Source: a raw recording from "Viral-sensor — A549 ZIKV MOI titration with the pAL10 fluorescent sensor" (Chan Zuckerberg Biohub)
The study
Live A549 human lung adenocarcinoma cells carrying a fluorescent Zika-virus sensor were filmed on a Dragonfly confocal. The set has one uninfected control well and Zika wells at MOI 0.2, 1 and 5, with 16 fields each; it belongs to a viral-sensor timelapse effort.

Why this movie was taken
It is one field of the MOI 5 well, not chosen for what it shows. Left panel: pAL10 fluorescence (GFP readout), white. From general knowledge, not the record, such sensors are anchored in the endoplasmic reticulum and move into the nucleus once cut by the viral protease. Right panel: label-free phase of the same field, one plane. 0.412 µm per pixel; 100 frames, 30 min apart, 0 to 49.5 h after the first frame; time since infection is not recorded. Fluorescence is a projection that may not span the cells' whole depth, reduced in size, at gamma 0.7 and fixed contrast; the brightest parts can saturate. Bleaching, drift and focus are uncorrected. Fields of one well can overlap, so they are not independent replicates.

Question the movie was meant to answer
Does the sensor's distribution or brightness change in cells exposed to Zika virus at MOI 5, in which cells and when, and does cell appearance change?

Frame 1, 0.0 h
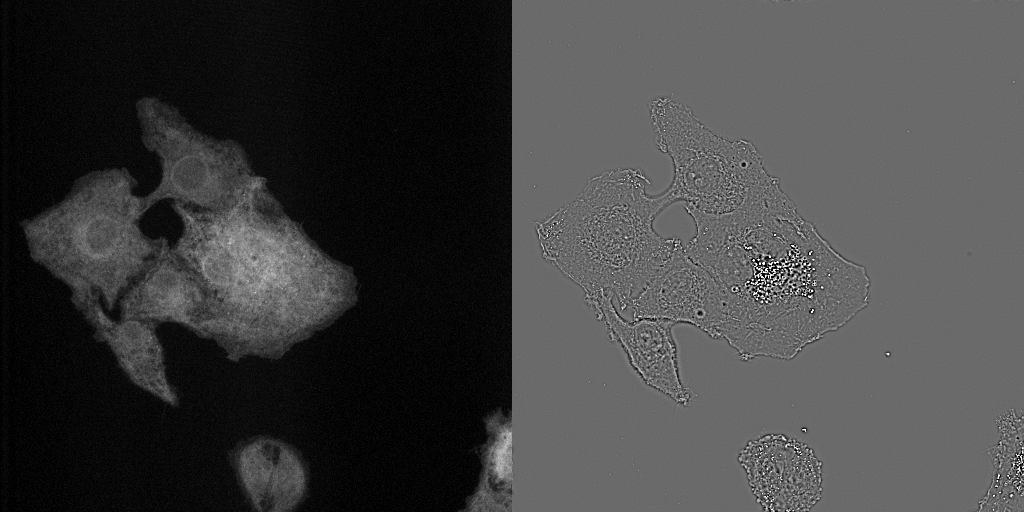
These A549 lung epithelial cells carry a sensor that most likely sits in the endoplasmic reticulum (ER), the membrane network that is continuous with the nuclear envelope. Zika virus translates its polyprotein and builds its replication compartments on this same membrane, where the viral NS2B-NS3 protease cuts the polyprotein. In sensors of this type, that protease also cuts the membrane tether, freeing the GFP part to enter the nucleus. The experiment therefore asks which cells make active protease, and when. At MOI 5 most cells should meet virus, but the time since infection is unknown.

The sensor now appears largely uncut. It forms a fine mesh through the cytoplasm and a thin rim around several nuclei, as expected for ER and nuclear envelope, and no nucleus clearly outshines its cytoplasm. The haze over the nuclei could be ER above or below them in the projection, or a little free sensor. The large cell in the cluster is brighter, probably from higher expression or thickness, and phase shows it packed with refractile granules beside the nucleus, perhaps lipid droplets or vesicles. The cells are spread and attached, with thin margins and contacts between neighbours, and none shows obvious death. Early infection could still be present without any visible sign.

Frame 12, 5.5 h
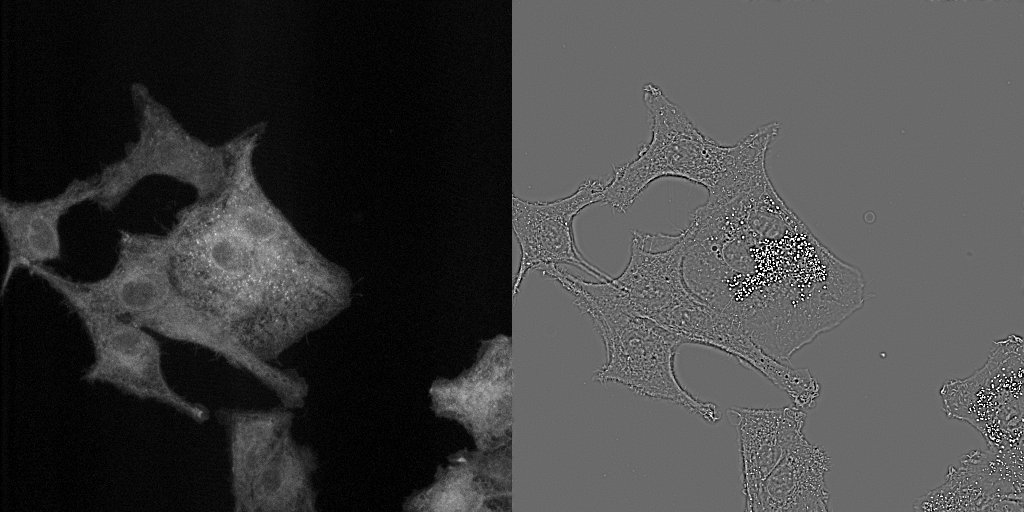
The cells are still cycling and migrating, and the sensor gives no sign of viral protease activity. The left cell of the cluster divided: by 1 h it had rounded up on radiating retraction fibres, and by 2 h two daughters lay apart, joined by thin strands. Both flattened again by about 3 h, one moving outward and the other rejoining the cluster. This rounding was therefore mitosis, not virus-induced death. The cell pair at the lower edge may also have been freshly divided at 0 h.

Several nuclei now look darker than the surrounding cytoplasm, with a faint rim, which fits uncut, ER-tethered sensor. They were hazier before, probably because less ER now overlies them as the cells spread.

The large cell shows two nuclear outlines, so it may be binucleate. Its refractile granules occupy more area, and sensor puncta have appeared near its nuclei. These could be ER remodelling, or sensor in vesicles or lysosomes; one cell cannot link them to Zika.

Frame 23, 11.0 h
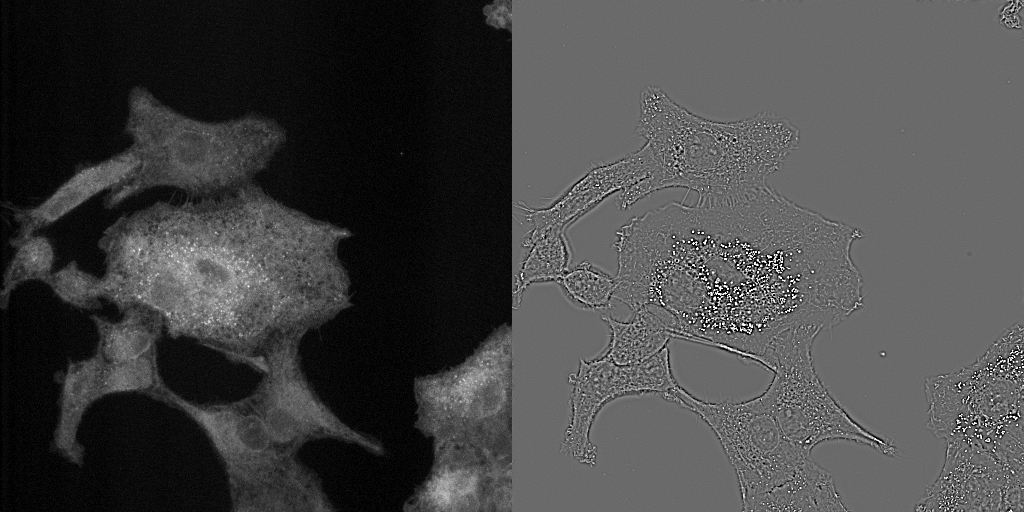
The cells keep dividing and moving, and still no nucleus clearly outshines its cytoplasm, so the sensor gives no sign of being cut. The lower cell of the cluster rounded up by 7.5 h, was two small bodies by 8 h and had spread again by 9 to 10 h, which fits a second mitosis. A third follows at the left edge: a flat cell rounds up on retraction fibres at 10.5 h, its nuclear outline lost, and by 11 h two compact bodies lie side by side. Any infection present has not stopped these cells from cycling.

The large cell now looks clearly binucleate: two sensor-poor nuclei stood out at 7.5 to 8 h, probably from failed cytokinesis or fusion before filming. It has broadened, leaving thin retraction fibres or filopodia toward its neighbours. Its granules now encircle both nuclei, and the sensor puncta persist around them. Vesicle or lysosome traffic could explain this, as could remodelled ER. Without nuclear sensor, nothing points to viral protease.

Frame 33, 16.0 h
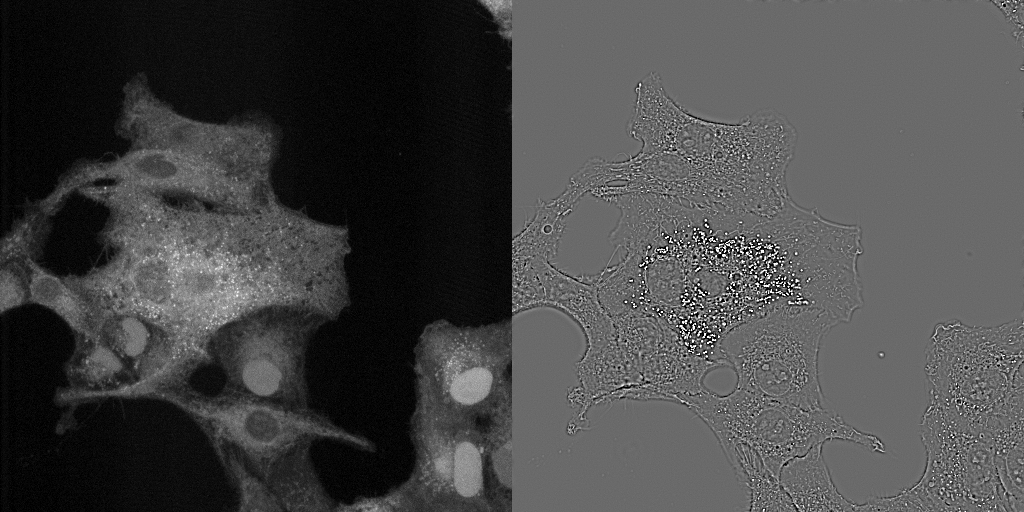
Several cells now show the response expected of active viral protease: sensor leaves the cytoplasmic network and accumulates in the nucleus. The switch is nearly synchronous. Both right-edge nuclei, the nuclei of two lower-left cells and that of the cell below the large one all reach the level of their surrounding cytoplasm between about 12 and 13.5 h, then brighten further. In the upper right-edge cell the nucleus rises from about two-thirds of its surroundings at 11 h to 1.6 times them by 16 h. The cytoplasm beside these nuclei dims or stays level while nuclear sensor rises, so relocation explains this better than higher expression, which should brighten both. These cells stay spread, with no rounding seen, so mitotic envelope breakdown is an unlikely cause.

The large binucleate cell, the upper cells and the spindle-shaped lower cell keep sensor-poor nuclei. They may be uninfected, or infected later or more slowly.

The right-edge cell loses most of its refractile granules by 15 to 16 h, while the large cell keeps its own, arguing against a field-wide focus shift. If they are lipid droplets, the virus may be consuming them, as reported for dengue [PMC3185800], but their identity is unconfirmed. The switched cells remain attached, so sensor cleavage appears to precede any visible death.

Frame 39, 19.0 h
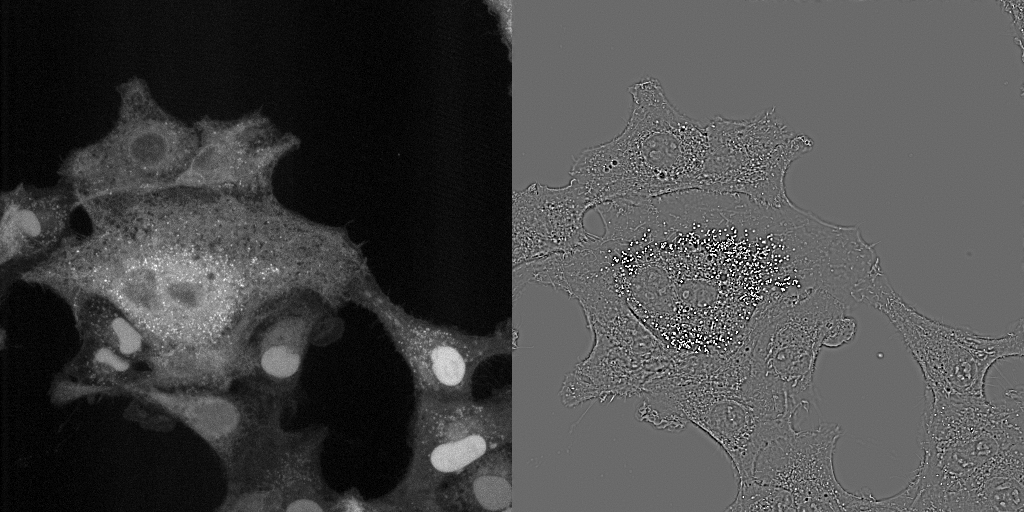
Viral protease activity is probably reaching more cells. The spindle-shaped lower cell, unswitched at 16 h, now joins them: its sensor-poor nucleus fills until it matches the cytoplasm by about 18.5 h and slightly exceeds it at 19 h. Its late switch suggests later infection or slower viral replication. The cell at the left edge has a sensor-rich nucleus from 18 h, but it may have switched while mostly out of view.

In the lower-left pair, cytoplasmic sensor fades to scattered puncta, and each nucleus becomes indented on the side facing a punctate region. In other Zika-infected A549 cells, replication vesicles and altered ER gather on one side of the nucleus at the microtubule-organizing centre, inside a vimentin cage [PMC13288479]. Such a body could press on the nucleus, but here that cause is a guess. The two nuclei lie close together, yet phase still shows an outline between them, so they probably belong to two neighbouring cells.

The upper right-edge cell stretches out to meet the large cell, so switched cells can still migrate. The large cell and upper cells keep sensor-poor nuclei. Round vacuole-like bodies appear beside one upper nucleus, without evidence of cleavage there.

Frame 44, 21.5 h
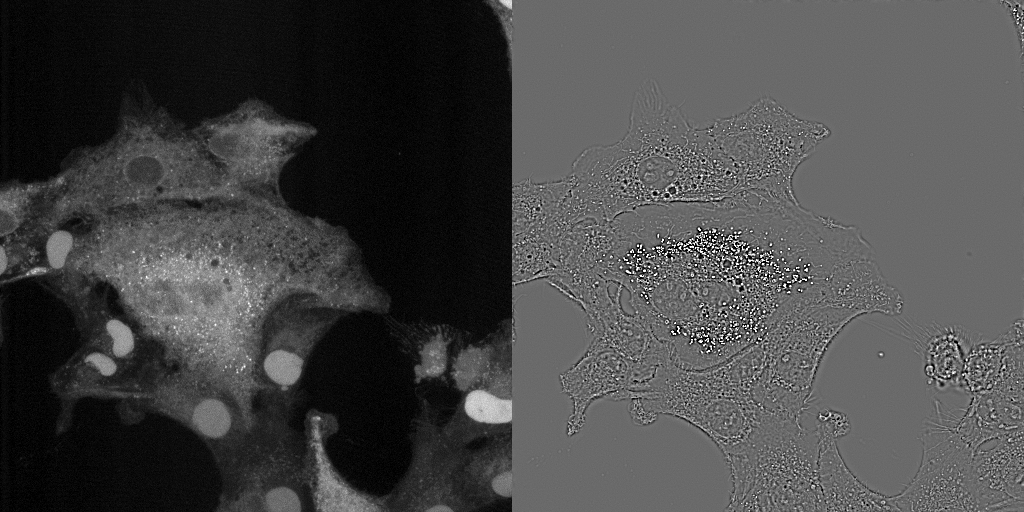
A cell with an active sensor switch appears to enter mitosis, so viral protease activity has probably not stopped its cell cycle. The upper right-edge cell keeps a sensor-filled nucleus through 20.5 h. By 21 h that nucleus has vanished and sensor fills the contracting cell, as expected when the nuclear envelope breaks down and frees cleaved sensor. By 21.5 h two rounded, blebbing bodies lie side by side with retraction fibres behind them, which fits cytokinesis. Death with nuclear rupture is less likely but possible; daughters that respread with sensor-rich nuclei would settle it. Loss of nuclear sensor here therefore does not mean the protease stopped.

The spindle-shaped lower cell's nucleus now clearly outshines its cytoplasm, strengthening the case for a late switch. The lower-left nuclei become more kidney-shaped. The upper cells stay unswitched. In the large cell, the nuclei blend into the cytoplasm by 21.5 h; this could be early sensor entry or ER overlying them, and is not yet a switch.

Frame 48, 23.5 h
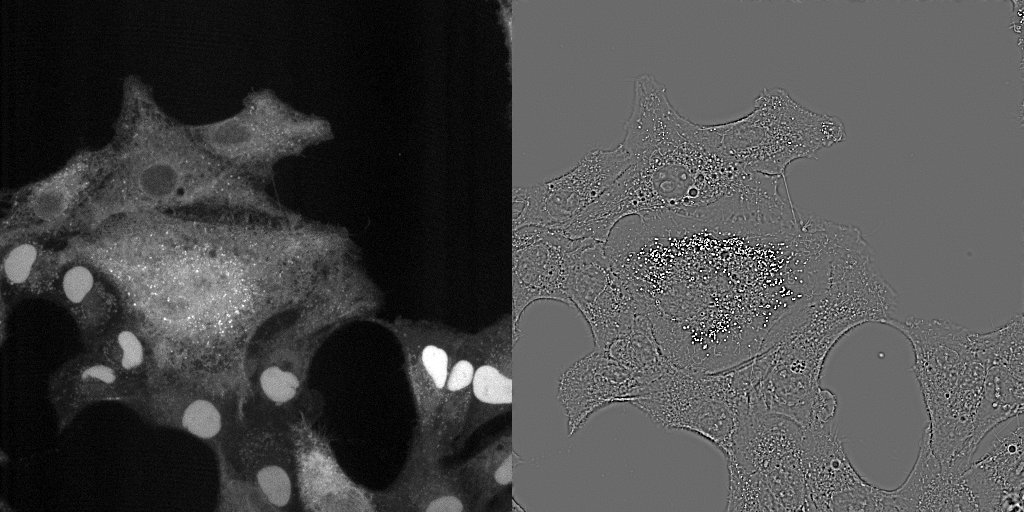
The upper right-edge cell has completed mitosis, which settles the question left open at 21.5 h and makes death with nuclear rupture very unlikely. By 22 h its two rounded bodies have respread, each with a nucleus only slightly richer in sensor than the still-bright cytoplasm. By 22.5 h both nuclei shine strongly while the cytoplasm dims. This fits rebuilt nuclear envelopes rapidly importing sensor already cleaved before division, so the refilling need not report new protease activity. A cell with cleaved sensor can therefore divide, though the boundary between the daughters is unclear and cytokinesis may be incomplete.

The large cell's two nuclei stand out as sensor-poor again at 22 h before blurring once more, so their earlier blending was probably overlying ER rather than sensor entry. The upper cells also remain unswitched, including one moving in from the left edge.

In the switched cell just below the large one, the nucleus becomes notched and vacuole-like bodies appear beside it, perhaps pressing on it as replication-associated membranes might.

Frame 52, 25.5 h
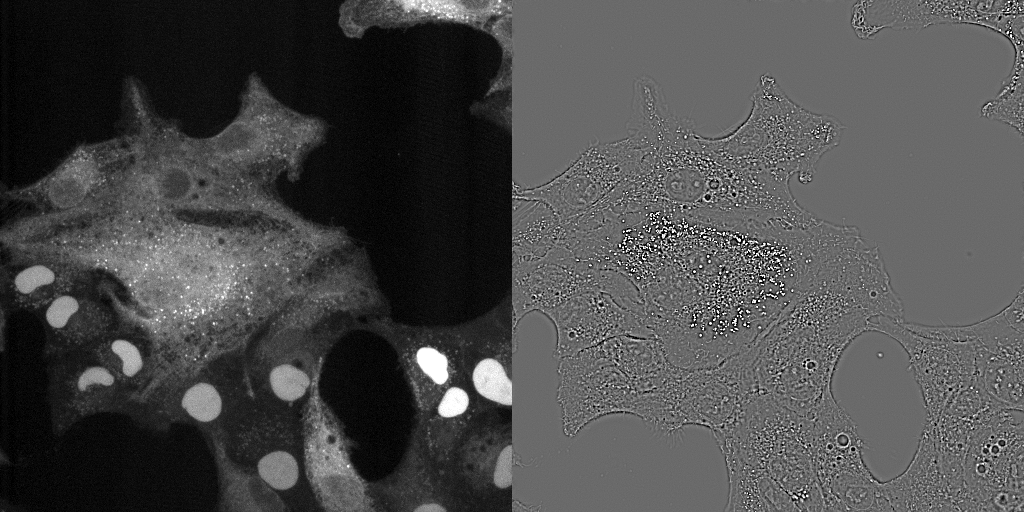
Infection of this field remains uneven: switched and apparently unswitched cells now touch, and no cell clearly switches in this interval. A cell with strong cytoplasmic sensor crawls up from the lower edge. Its ruffled front narrows into a thin process that slips between the gap and a switched neighbour, and by 25 to 25.5 h its nucleus shows as sensor-poor. Round sensor-free bodies appear in its cytoplasm, matching vacuole-like bodies in phase. Such bodies therefore also occur without detectable cleavage and are weak evidence of infection.

In the switched cell below the large one, the nuclear notch deepens at 24.5 h but has nearly smoothed out by 25.5 h. A shifting force from cytoskeleton or neighbours therefore explains it better than a fixed replication compartment. The left-edge nucleus meanwhile becomes bean-shaped.

At the right edge, the two nuclei left by the earlier division stay sensor-filled and slide past each other. Fluorescence resolves no boundary between them, so two separate daughters and one binucleate cell both remain possible. The large and upper cells remain unswitched and motile. A bright newcomer enters at the upper right, its nucleus not yet readable.

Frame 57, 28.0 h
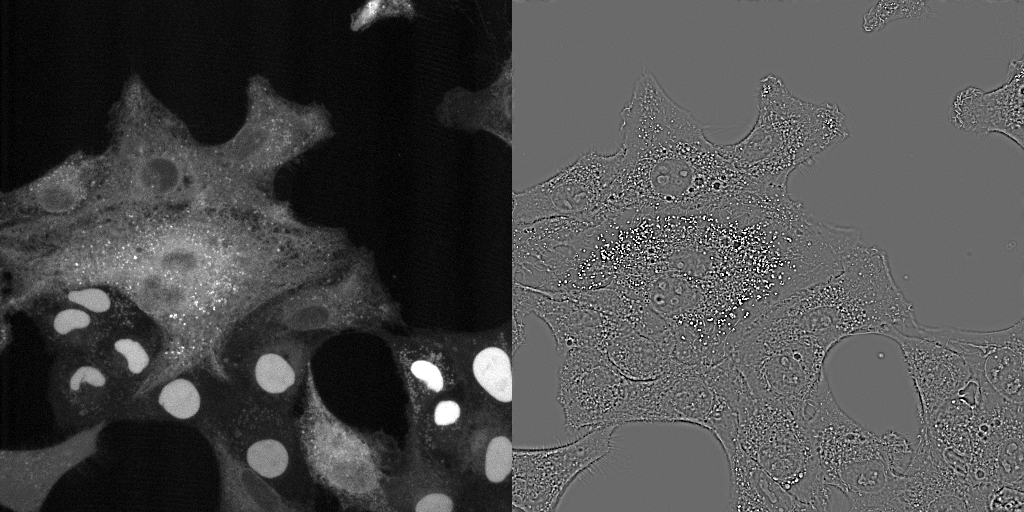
Infection stays uneven, with no clear new switch. The large cell remains apparently uncut: its two nuclei re-emerge sensor-poor, one from 26.5 h and the other by 28 h, as overlying ER probably thins. A neighbour beside its right flank also shows a sensor-poor nucleus by 27.5 h, as does the upper cell. The bright cell at the lower gap shortens and broadens, its nucleus still no brighter than its cytoplasm.

A cell creeping in at the lower left changes abruptly. At 27.5 h its cytoplasm is dim and speckled, with a sensor-rich patch, probably its nucleus, just entering view. By 28 h sensor fills the narrowing cell evenly and retraction fibres line its edges. This fits a switched cell entering mitosis, as its nuclear envelope breaks down and frees cleaved sensor; rupture of the nucleus is the alternative.

The switched nuclei elsewhere keep their sensor while being reshaped. One lower-left nucleus curls into a horseshoe, deepening an indentation present for hours. That persistence suggests a stable perinuclear body, perhaps viral membranes or the cell's own centrosome region. The nucleus nearer the gap is notched again at 26 to 27.5 h, then rounds, so its deformation still looks transient. Above the horseshoe, the left-edge nucleus elongates as it travels inward beside another. The two divided right-edge nuclei look more compact, a possible stress sign, but the cells remain attached.

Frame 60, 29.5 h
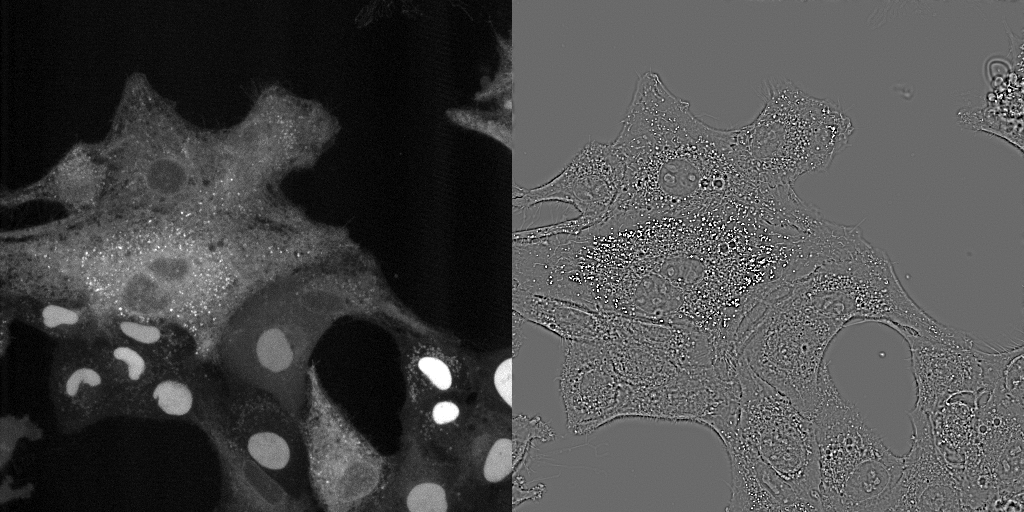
Switched cells are meeting different fates, with two apparently in mitosis and one probably dying. The cell between the large cell and the gap releases sensor from its nucleus: filled through 29 h, the nucleus has dimmed by 29.5 h while the cytoplasm brightens evenly to the cell's borders, and neighbouring switched nuclei hold steady, so bleaching cannot explain it. The cell is still spread. An envelope becoming leaky as mitosis begins is the best explanation, since the right-edge cell released its sensor just before dividing. A ruptured envelope remains possible; rounding into two daughters would exclude it.

The lower-left cell, evenly sensor-filled at 28 h, rounds up on long radiating retraction fibres at 28.5 to 29 h. By 29.5 h two ruffling margins lie at the edge with sensor retained. This fits division, although most of the cell is out of view.

The upper right-edge cell behaves differently. A very bright, nucleus-like patch sits at its edge at 28.5 h; by 29 h it is gone and phase shows a mass of bulging, bleb-like bodies, with no smooth sphere or even filling by sensor. Death is more likely than division here, though it too is partly hidden.

The large cell, its right-flank neighbour and the bright cell at the gap still keep sensor-poor nuclei, so no new switch is evident.

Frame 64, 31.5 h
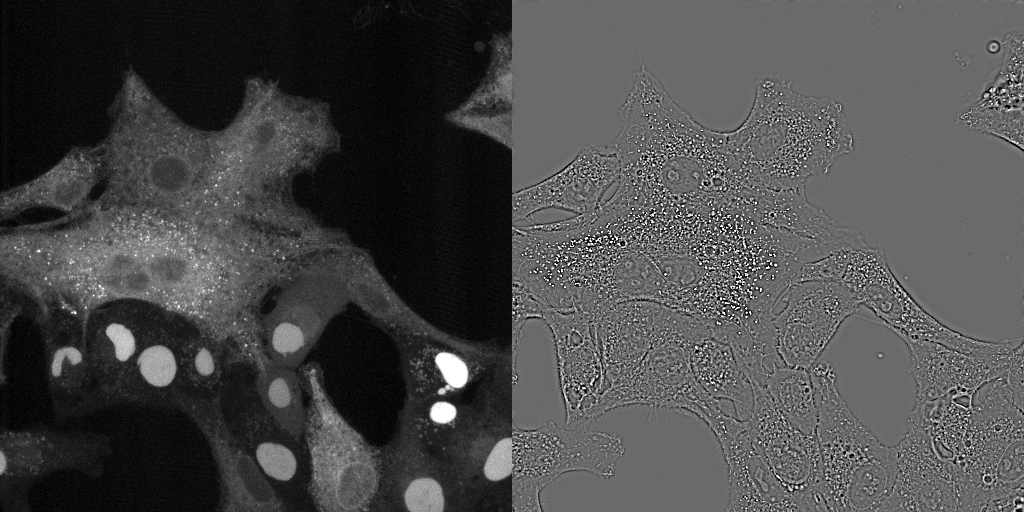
The switched cell beside the gap goes through mitosis. By 30 h its nucleus has vanished and sensor fills the contracting cell evenly. Two rounded daughters lie apart by 30.5 h, faint nuclei reappear by 31 h, and both outshine their cytoplasm by 31.5 h. The earlier dimming was therefore probably the envelope becoming leaky as mitosis began. Rebuilt envelopes then re-import cleaved sensor, as in the right-edge division, so infection, if present, has not blocked division here either.

At the lower left, a spread cell with speckled cytoplasm crawls back into view by 31 h, and a sensor-rich nucleus begins to show at 31.5 h. It is probably a daughter of the cell that rounded up there at 28.5 to 29 h, which would mean that its nucleus refilled after division too.

The upper right-edge mass does not respread. It stays a cluster of refractile bodies and sheds round fragments, so death now looks the better reading.

The large cell, its right-flank neighbour, the bright cell at the gap and the upper cells keep sensor-poor nuclei. Small bright bodies between the compact right-edge nuclei could be nuclear fragments or sensor aggregates, perhaps a sign of stress.

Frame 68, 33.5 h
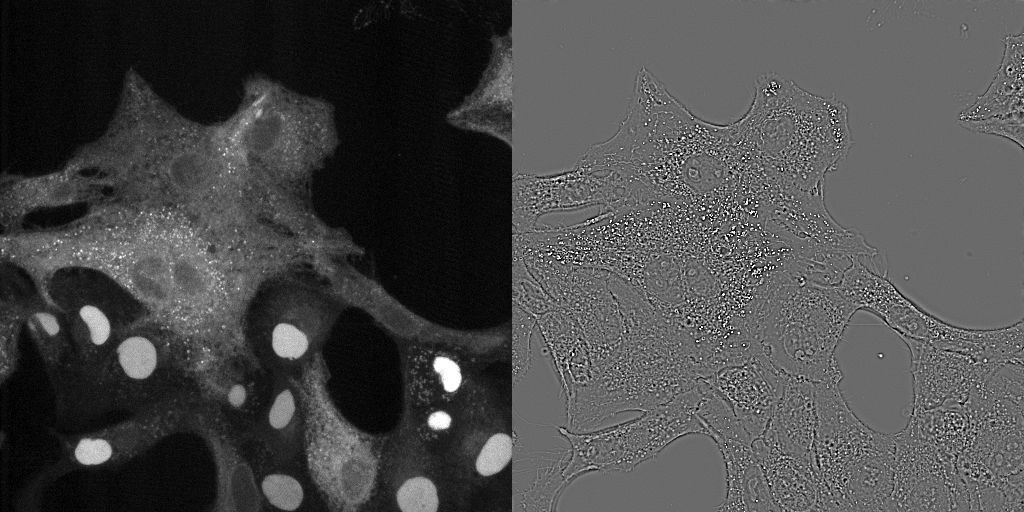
The cell beside the gap finishes recovering from mitosis. Its upper daughter's cytoplasm, still bright at 31.5 h, fades by about 33 h while the nucleus stays filled and the cell flattens. Continued nuclear import of sensor cut before division explains this, though thinning of the spreading cell also contributes.

The switched cell at the lower left crawls inward and touches its neighbours by 33.5 h, so active protease has not stopped migration. No new switch is evident: the large cell, upper cells and bright cell at the gap keep sensor-poor nuclei. The large cell pushes a granule-filled lobe down among switched cells, so contact alone has not yet produced detectable cleavage.

Some switched cells look strained. One arm of the horseshoe nucleus thins and dims, perhaps by folding or rotating. A compact, granular cell beside the lobe has a smaller, dimmer nucleus. At the right edge, the upper nucleus indents, the lower shrinks, and the small bodies between them largely disappear. These could be early damage or crowding; none of these cells has clearly died.

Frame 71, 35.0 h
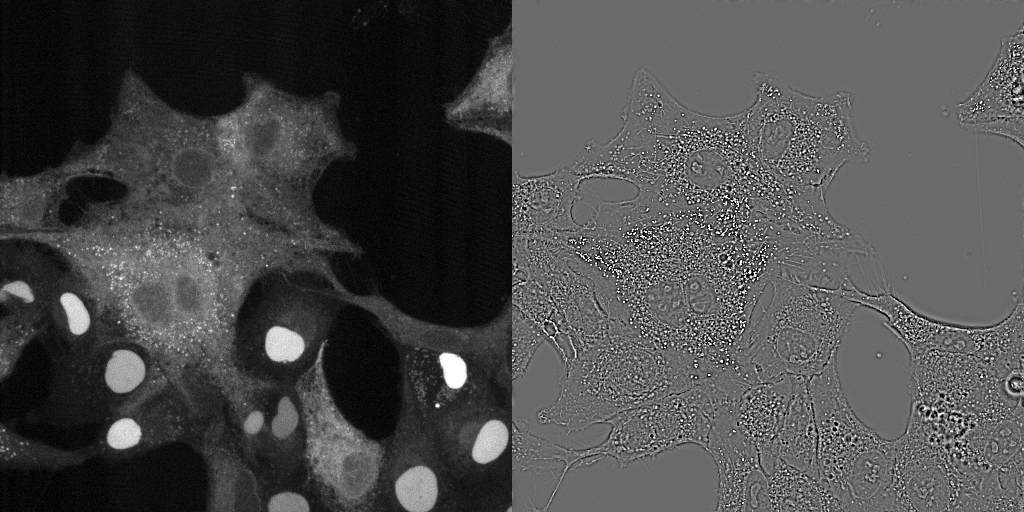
A switched cell at the right edge has very probably died, the first death seen fully in view. Its lower sensor-filled nucleus, compact at 33.5 h, collapses to a small cupped remnant by 34 h as phase shows a cluster of bubbling bodies at the same place. By 34.5 h the nuclear sensor is gone except for a speck, and by 35 h only a refractile cluster remains. Unlike the earlier mitoses, no sensor-filled rounded cell or daughters appear, so cleaved sensor probably escaped through a ruptured membrane. The nucleus had about halved in area between 25.5 and 33.5 h, which now looks like pre-death condensation. Apoptosis ending in lysis would fit, but the route, and Zika as its cause, are unproven.

The neighbouring upper nucleus stays bright and sharply bounded, so the two nuclei probably belonged to separate daughter cells.

The large cell withdraws its left extension while both nuclei stay sensor-poor, and no new switch is evident. The horseshoe nucleus continues to deform without losing its sensor.

